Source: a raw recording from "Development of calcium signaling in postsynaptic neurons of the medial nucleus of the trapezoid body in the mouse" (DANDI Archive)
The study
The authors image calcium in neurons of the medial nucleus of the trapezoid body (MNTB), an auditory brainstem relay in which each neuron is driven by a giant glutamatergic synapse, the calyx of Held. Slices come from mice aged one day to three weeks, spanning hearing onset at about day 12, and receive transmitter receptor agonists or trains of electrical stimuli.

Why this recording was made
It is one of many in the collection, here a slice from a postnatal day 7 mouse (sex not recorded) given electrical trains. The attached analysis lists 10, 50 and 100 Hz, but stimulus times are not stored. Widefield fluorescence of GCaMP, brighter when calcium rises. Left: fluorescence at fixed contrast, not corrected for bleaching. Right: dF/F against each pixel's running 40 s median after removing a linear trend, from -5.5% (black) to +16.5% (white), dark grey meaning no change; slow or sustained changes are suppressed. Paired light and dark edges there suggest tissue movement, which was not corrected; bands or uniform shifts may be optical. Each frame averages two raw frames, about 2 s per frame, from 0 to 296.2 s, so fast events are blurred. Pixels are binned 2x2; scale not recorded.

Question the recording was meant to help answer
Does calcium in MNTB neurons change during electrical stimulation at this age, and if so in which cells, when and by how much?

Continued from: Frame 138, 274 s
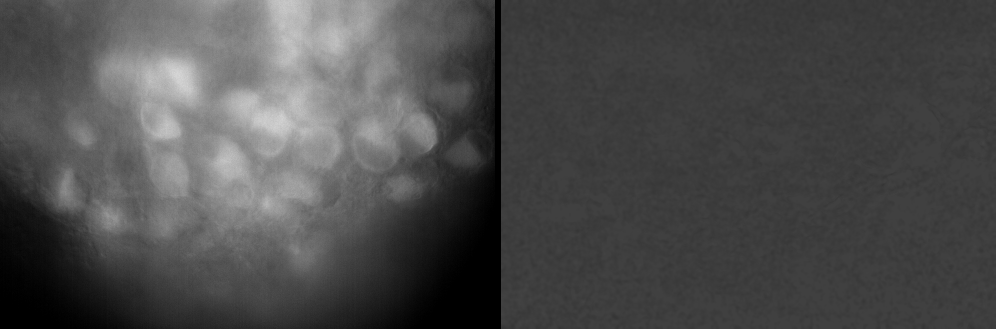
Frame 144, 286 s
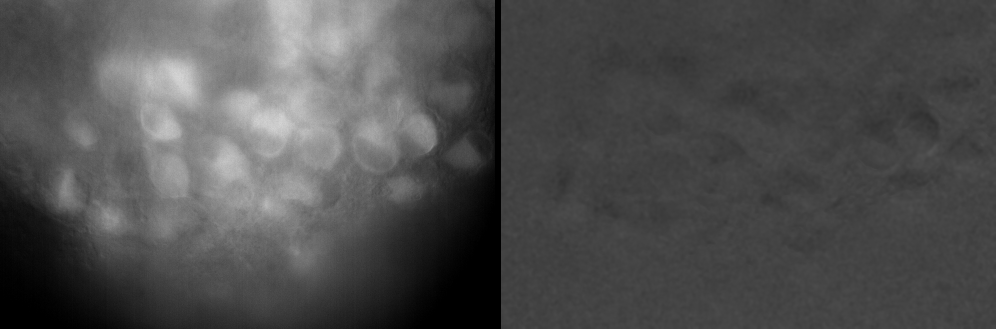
The slice keeps creeping toward its cell-poor margin, and its principal neurons show no calcium response of their own. From about 280 s, shallow deficits grow steadily to between 0.5 and 1% along the side of several somata facing away from that margin, with faint pale rims opposite, clearest in the lateral cells. Calcium clearance should dim whole somata, yet these interiors mostly stay near baseline and brightness hardly changes in the raw image.

The creep itself is small, a few percent of a soma diameter over 12 s, and no faster than before. The onset of the deficits falls just as a centred 40 s window would start running past the end of the recording. With fewer later frames to balance earlier ones, slow drift that had been hidden would show up, so this need not be faster movement or an approaching event.

The small dip at 274 s lifts in cells and cell-poor tissue alike, as an optical shift would.

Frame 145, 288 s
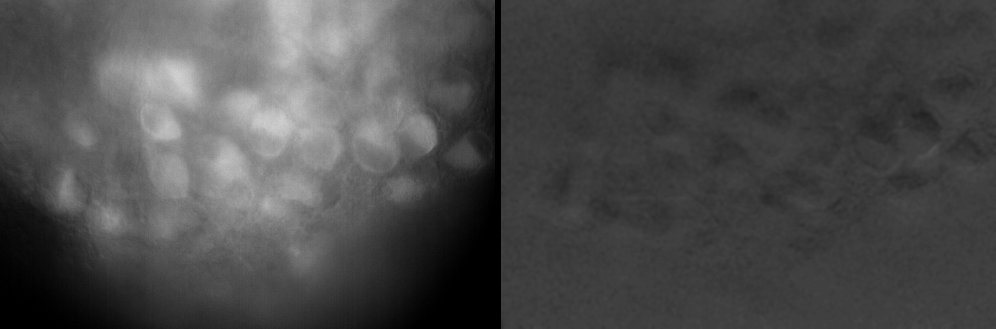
The principal neurons still show no calcium response; two changes overlap instead. From 286 to 288 s, somata, neuropil and cell-poor tissue all fall by about 0.5 to 1% dF/F. A drop shared with tissue that holds few labelled cells is more likely an optical or illumination shift, like the one at 274 s, than calcium being cleared from every neuron at once.

On top of that, the side of several somata facing away from the cell-poor margin deepens slightly more, to about 2% below baseline, and one far-lateral cell gains a clearer bright rim on its opposite side. The margin-facing parts of a central and a lateral soma hold near "no change" while their surroundings dip, as expected if these cells keep creeping toward the margin; the pixels setting their own baseline could look the same. Neither needs calcium entry. The somata barely change in raw fluorescence, so the shortened end-of-recording baseline may exaggerate the drift.

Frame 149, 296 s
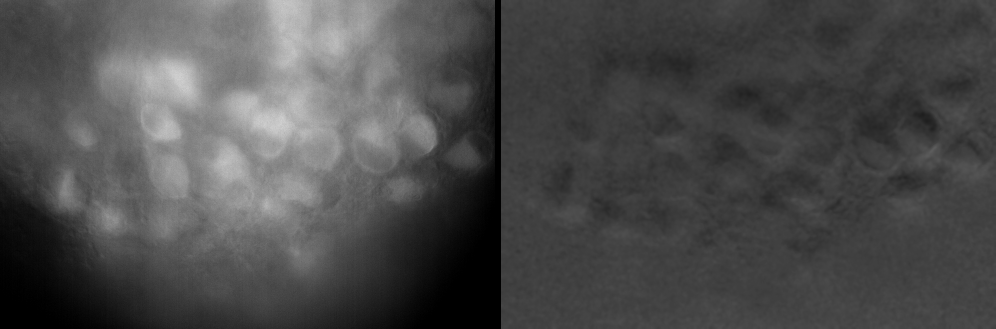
The recording ends with no new calcium response in the principal neurons, while the slice keeps creeping toward its cell-poor margin. The shared dip lifts at 290 s in cells and cell-poor tissue alike, and a similar, smaller one returns by 294 s, which supports an optical origin. From 290 to 296 s the deficits on the sides of the somata facing away from the margin deepen to about 2%. One lateral soma gains a paired dark and pale line along its margin-facing rim, as a bright cell outline shifting outward would produce. Raw brightness barely changes, and the shrinking baseline window may exaggerate the drift.

Over the whole movie, two kinds of change stand out. Shared brightenings at 60, 120 and 180 s, growing from about 1 to 12% and each fading within tens of seconds, are best read as diffuse calcium responses to three trains, mostly from cells and processes out of focus. Separately, at least five single somata brightened slowly, one after another, and then faded over a minute or more. No soma showed a clean rise and decay with each train, so responses of individual neurons remain unmeasured.

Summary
Each MNTB principal neuron is normally driven by a calyx of Held. In other work its activity lets calcium into the soma through glutamate receptors and, more strongly, through channels opened by spikes (PMC7689866); pumps and exchangers then clear it. Here the nucleus showed two separate behaviours.

First, somata, neuropil and cell-poor tissue brightened together at 60, 120 and 180 s, by about 1, 9 and 12%. Each rise took a few seconds at most; the small one faded in about 10 s, the larger two lost half in 7 to 8 s and the rest over 30 to 40 s. The two larger events also pushed the slice away from its cell-poor margin, by about a third of a soma diameter and then by most of one, and it slowly crept back. No event came at 240 s.

Second, single somata brightened slowly as whole cells, one after another: a lateral cell (0 to 50 s), its neighbour (to about 100 s), a central cell (40 to 84 s), a pale cell between them (90 to 126 s) and one near the margin (80 to 124 s). Each gained roughly 5 to 8% over its surroundings and later faded, while their neighbours mostly dimmed.

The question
Calcium probably did change with stimulation, but mainly as a diffuse signal. Three growing events 60 s apart fit three trains at 10, 50 and 100 Hz. Another recording from the same animal, apparently of the same cells, also has three, at about 120, 180 and 240 s. At its second event the rise followed the pattern of GCaMP fluorescence, and two somata jumped by about 4 to 5% over their surroundings before the tissue moved. In the present movie most somata in focus gained no more light than the tissue between them, so the responding cells are probably deeper ones. The margin soma at 120 s, and one of a blurred pair at 180 s, rose further and stayed bright; they are the best single-cell candidates, but movement could have contributed. Stimulus times are missing and background was not subtracted, so the train assignment is inferred and true amplitudes are probably larger. The slow rises are not locked to the trains, although the central cell climbed faster from 60 s.

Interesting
1. Single neurons brighten in sequence and then fade (0 to 126 s). Their staggered timing, whole-soma filling and lack of a surrounding dark ring argue against focus drift; I am fairly confident that this is calcium. It could be failing calcium control after slicing: in neonatal cortical slices, injured GCaMP-filled neurons are most abundant at the surface and do not join evoked activity (PMC11232372). A viability dye, a calcium-insensitive second fluorophore and depth stacks would test it.

2. The trains seem to light the haze more than the cells in focus (120 and 180 s). Healthy deeper neurons responding beneath damaged surface ones would explain this; so could background light or a stimulus artefact. Logged stimulus times, optical sectioning, tetrodotoxin, glutamate receptor blockers and a GCaMP-free slice would separate these.

3. The slice moves with each of the larger events and takes minutes to return. Activity-driven swelling, an electrode effect or a bath disturbance are all possible; the bright arc at 182 s favours a mechanical cause, with low confidence. Sham trains and trains in receptor blockers would tell.

4. By 296 s some somata look like bright rings around dimmer interiors, including the lateral and pale cells that had brightened. Falling calcium or loss of indicator, a changed focal plane around a GCaMP-poor nucleus, or swelling could do this. Confocal stacks with nuclear and membrane dyes would distinguish them.

